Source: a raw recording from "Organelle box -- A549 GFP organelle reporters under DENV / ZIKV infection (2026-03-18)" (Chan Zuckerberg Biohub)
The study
Live human lung adenocarcinoma A549 cells, each well carrying one GFP-tagged organelle marker (six in all), are imaged in 3D every 6 h under Dengue virus, Zika virus or uninfected conditions (two uninfected replicate wells). The collection lets organelles be compared across conditions over time.

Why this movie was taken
It is one of 9 fields of the Zika virus well D4 with this marker; nobody chose it for what it shows, and it may be uneventful. Fields of one well may overlap and are not independent replicates. Left: GFP-ATG101, a marker for autophagosome formation sites, as a maximum projection that may not span the full cell depth (gamma 0.7, fixed contrast; brightest parts can saturate). Right: label-free phase, one plane, reconstructed from brightfield. Spinning-disk confocal, 0.353 µm per pixel. Only 4 frames, at 0, 6, 12 and 18 h after the first; filming began a few hours after virus was added, dose not given. No channel reports which cells are infected. Cells can move, divide or detach unseen between frames. Bleaching, drift and focus are uncorrected.

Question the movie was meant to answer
In a well given Zika virus, do the distribution and brightness of GFP-ATG101, and the number and shape of the cells, change over 18 h or stay the same, and how does this compare with the uninfected and Dengue wells?

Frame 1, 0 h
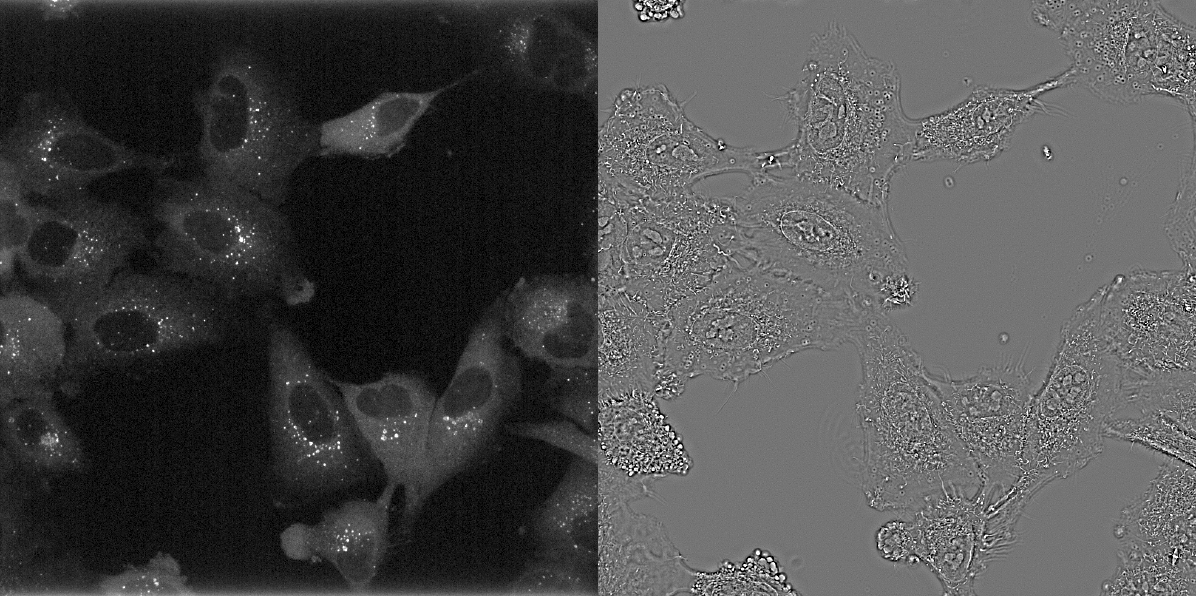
These A549 cells run a basal autophagy programme, and GFP-ATG101 reports its first step. ATG101 pairs with ATG13 in the ULK1 complex, with FIP200. From other work, this complex is largely cytosolic while mTORC1 restrains it, then gathers near the ER, usually for minutes, to start an autophagosome. Zika virus copies itself on remodelled ER and, in other cell types, can alter mTOR signalling and ER-phagy, so infection might change how often these sites form.

A few hours after virus addition, most cells hold diffuse ATG101 in the cytoplasm, with darker nuclei, plus bright puncta clustered beside the nucleus, often on one side. Some puncta are probably initiation sites; the largest, a few almost ring-like, could instead be tagged protein on or in later compartments, or autofluorescent lysosomes. One spindle-shaped cell has a much brighter cytoplasm, which may reflect more tagged protein or a thicker cell body.

The cells are mostly flat, spread and joined in loose islands around open substrate. A few at the edges are compact, granular or blebbed, and may be stressed, dying or about to divide. Without an infection reporter, none of this can be credited to Zika; it serves as the baseline.

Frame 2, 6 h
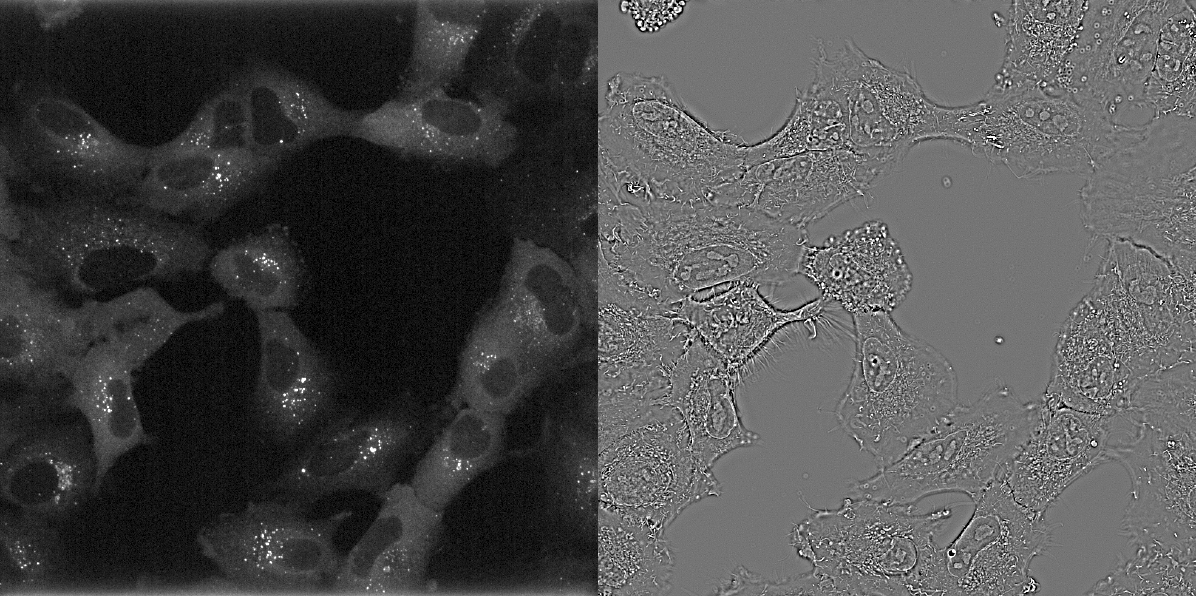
The cells have been crawling, spreading and remodelling their contacts, while their ATG101 pattern stays much the same. Their cover of the substrate grows from about 54% to 65%. Most still combine diffuse cytoplasmic protein with puncta on one side of the nucleus. Initiation sites usually last minutes, so the pattern persisting for 6 h would mean either steady renewal or longer-lived compartments holding the tag; frames this far apart cannot separate these.

Cells vary: some have dense clusters, while a few with brighter diffuse ATG101 show only sparse puncta. The number of puncta per cell area hardly changes, and they are no larger across the field.

Neighbours now link into bridges and chains with smooth concave edges, as expected where actomyosin tension pulls between anchored ends. One cell in the left group bears a fringe of fine fibres, probably retraction fibres left as its edge withdrew. The bright spindle cell may now be the broader, dimmer one nearby, which would favour thickness as the cause, but its identity is uncertain.

Most cells remain spread, with no widespread loss. One near the centre is compact and covered in small blebs, yet keeps a bright cluster beside its nucleus; it may be stressed or only loosely attached. Similar cells at 0 h, and in uninfected wells, mean that nothing here points specifically to Zika.

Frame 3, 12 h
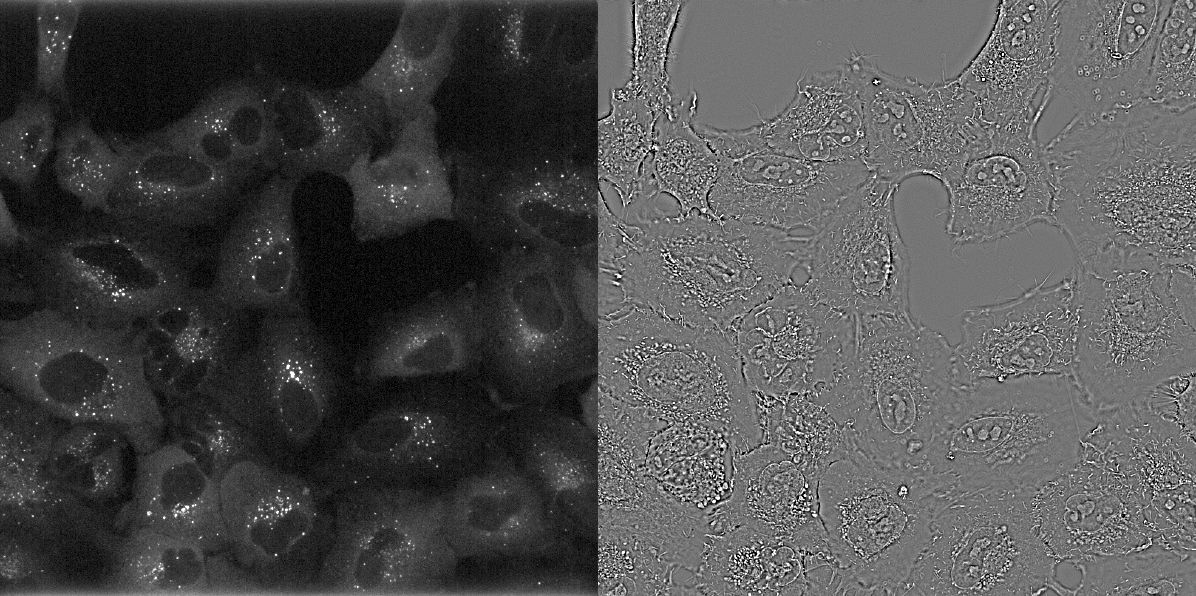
The cells have closed much of the open substrate, turning loose chains into a more continuous sheet around a smaller gap. Their cover rises from about 65% to 84%, the largest step so far, and roughly 30 cell bodies now occupy the field against about 25 before; crawling, spreading and division could all contribute, but no mitosis is caught. The population is therefore still motile, with no sign of widespread loss.

ATG101 still combines diffuse cytoplasmic protein with puncta beside the nucleus, at much the same number per cell area. In the central cell the cluster now lies on the opposite side of the nucleus, if this is the same cell, suggesting that the compartments holding it, or the nucleus, moved.

A few cells in the left group now look different: fine, crowded puncta lie among several dark, rounded areas, and one neighbour is coarsely granular in phase. In the clearest such cell, phase shows envelope-like outlines and nucleolus-like bodies in the dark areas, so they are probably nuclear lobes or several nuclei bent around a granular zone, rather than vacuoles. In Zika-infected astrocytoma cells a juxtanuclear replication compartment bends the nucleus this way, in some cells by 12 h after infection [PMC8699624], so infection is possible. Uninfected A549 cells in this dataset also have lobed and multiple nuclei, so abnormal division is an equally good explanation.

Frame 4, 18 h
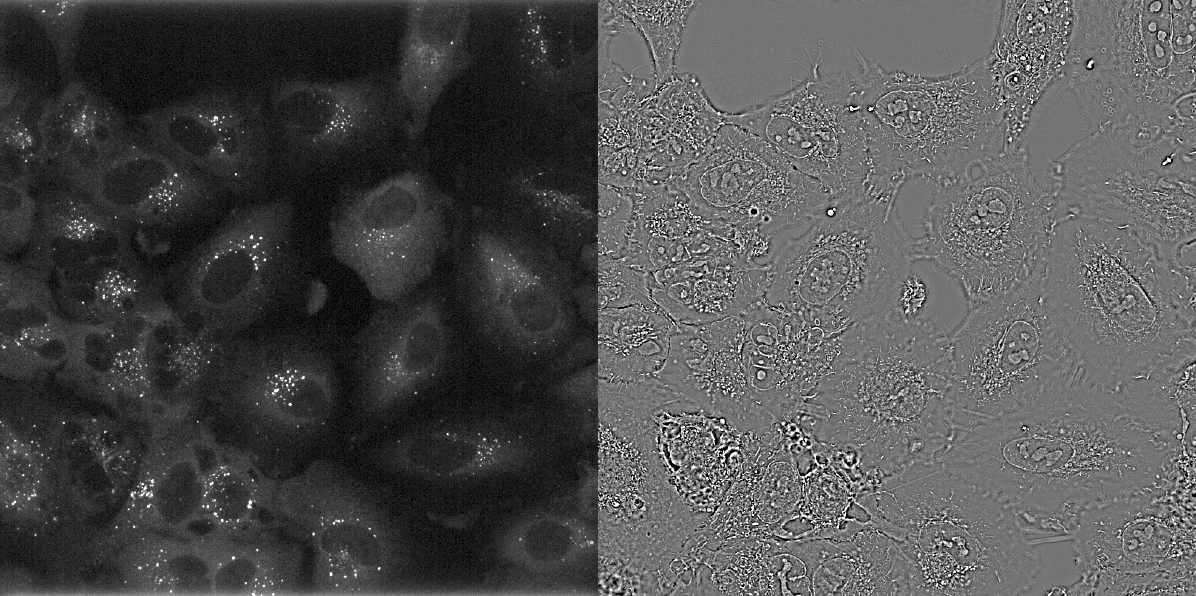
Part of the left group now looks stressed while most cells stay spread and healthy-looking. At least one cell there is strongly refractile and irregular in phase, probably the granular cell already there at 12 h, with further refractile blebs beside it; refractile material rises from about 2% to 5% of the cell area. Early death would fit, and Zika can kill cells with vacuolation in other work [PMC6971992], but infection remains unreported.

More cells on the left also have dark areas interrupting the diffuse ATG101. Several contain nucleolus-like bodies within an envelope, so they are probably lobed or multiple nuclei curved around a granular zone full of puncta. A few others are smooth and empty in phase, and could be gaps between cells or large vacuoles.

ATG101 puncta persist even among these abnormal cells, so autophagy machinery has not obviously dispersed. To the right, cells keep one-sided clusters; the elongated cell still has its cluster at the same end of its nucleus, suggesting stable internal polarity. The number of puncta per cell area does not rise, though the brightest are slightly denser.

Cells have moved further into the central gap, but overall cover has levelled off. A small granular body left there holds diffuse ATG101 without clear puncta or a nucleus, probably a shed cell fragment; uninfected fields contain similar ones.

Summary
These A549 cells keep an autophagy-initiation system running while they crawl and gather into a sheet. From other work, ATG101, as part of the ULK1 complex, is largely cytosolic and gathers briefly near the ER to start autophagosomes. In every frame, most cells show diffuse GFP-ATG101 outside the nucleus plus puncta beside it, often on one side. At 0 h, loose islands surround open substrate and cover about 54% of the field. By 6 h, cells have spread to about 65% and linked into bridges and chains, one with probable retraction fibres, and one compact, blebbed cell sits near the centre. By 12 h, they cover about 84%, and a few cells on the left show fine puncta among several dark rounded areas. By 18 h, cover has levelled off, more cells there look this way, and some nearby material is coarse and refractile, consistent with stress or early death. In phase, many of the dark areas look like lobed or multiple nuclei rather than vacuoles. Cells to the right stay spread with ordinary puncta. Cell bodies in view rise from roughly 20 to about 30 by 12 h and then hold, through migration, division or both, with no widespread loss.

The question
Partly answered. In this field the typical ATG101 distribution stays the same from 0 to 18 h. Puncta number stays near 17 to 18 per 1000 µm² of cell, and diffuse brightness falls only slightly by 18 h, with bleaching and focus uncorrected. Cell cover and number increase, most between 6 and 12 h. Shape changes from loose, stretched groups to a fuller sheet, and a left-hand subset looks abnormal at 12 and 18 h.

Compared with other wells, the growth in cover is ordinary: three uninfected fields go from 56–59% to 82–85%, and one Dengue field from 62% to 78%. Multilobed nuclei, one-sided clusters and blebbed cells occur without virus. Two late trends differ. Refractile area rises in both Zika fields examined (about 2% to 5–7% of cell area) but falls in the uninfected and Dengue fields. The brightest puncta become denser in both Zika fields (about 3 to 5 per 1000 µm²), while the uninfected fields stay flat or fall and Dengue barely rises. These are few fields, with only one Zika well; one uninfected field is partly out of focus at 18 h. The trends are leads, not proof, and no cell can be called infected.

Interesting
1. The puncta favour one side of the nucleus at every time, as they do in uninfected cells, so the pattern needs no virus. Initiation sites can form across the ER, so some puncta may be slower compartments gathered near the centrosome, such as lysosomes holding tag or autofluorescence. The clustering is clear, its identity is not. Test with minute-scale imaging, FIP200, WIPI2 and LAMP1 co-labelling, and untagged cells.

2. Cells with several dark rounded areas gather puncta in a granular zone between them (12 and 18 h). Nucleolus-like bodies inside several of these areas make lobed or multiple nuclei the likeliest reading. Zika replication vesicles cluster on one side of the nucleus in A549 cells [PMC13288479], and in astrocytoma cells the compartment bends the nucleus [PMC8699624], but uninfected A549 cells here are also multilobed. I am fairly sure of the pattern, unsure of the cause. Test with a DNA dye, a membrane marker and staining for Zika envelope or double-stranded RNA, scored against uninfected wells.

3. Some cells with brighter diffuse ATG101 have sparse puncta, including one beside the gap at 18 h. They may recruit less ATG101 to sites, express more tag or simply be thicker. My confidence is low. Test by normalising to a cytosolic volume marker and checking whether mTOR inhibition produces puncta in these cells.

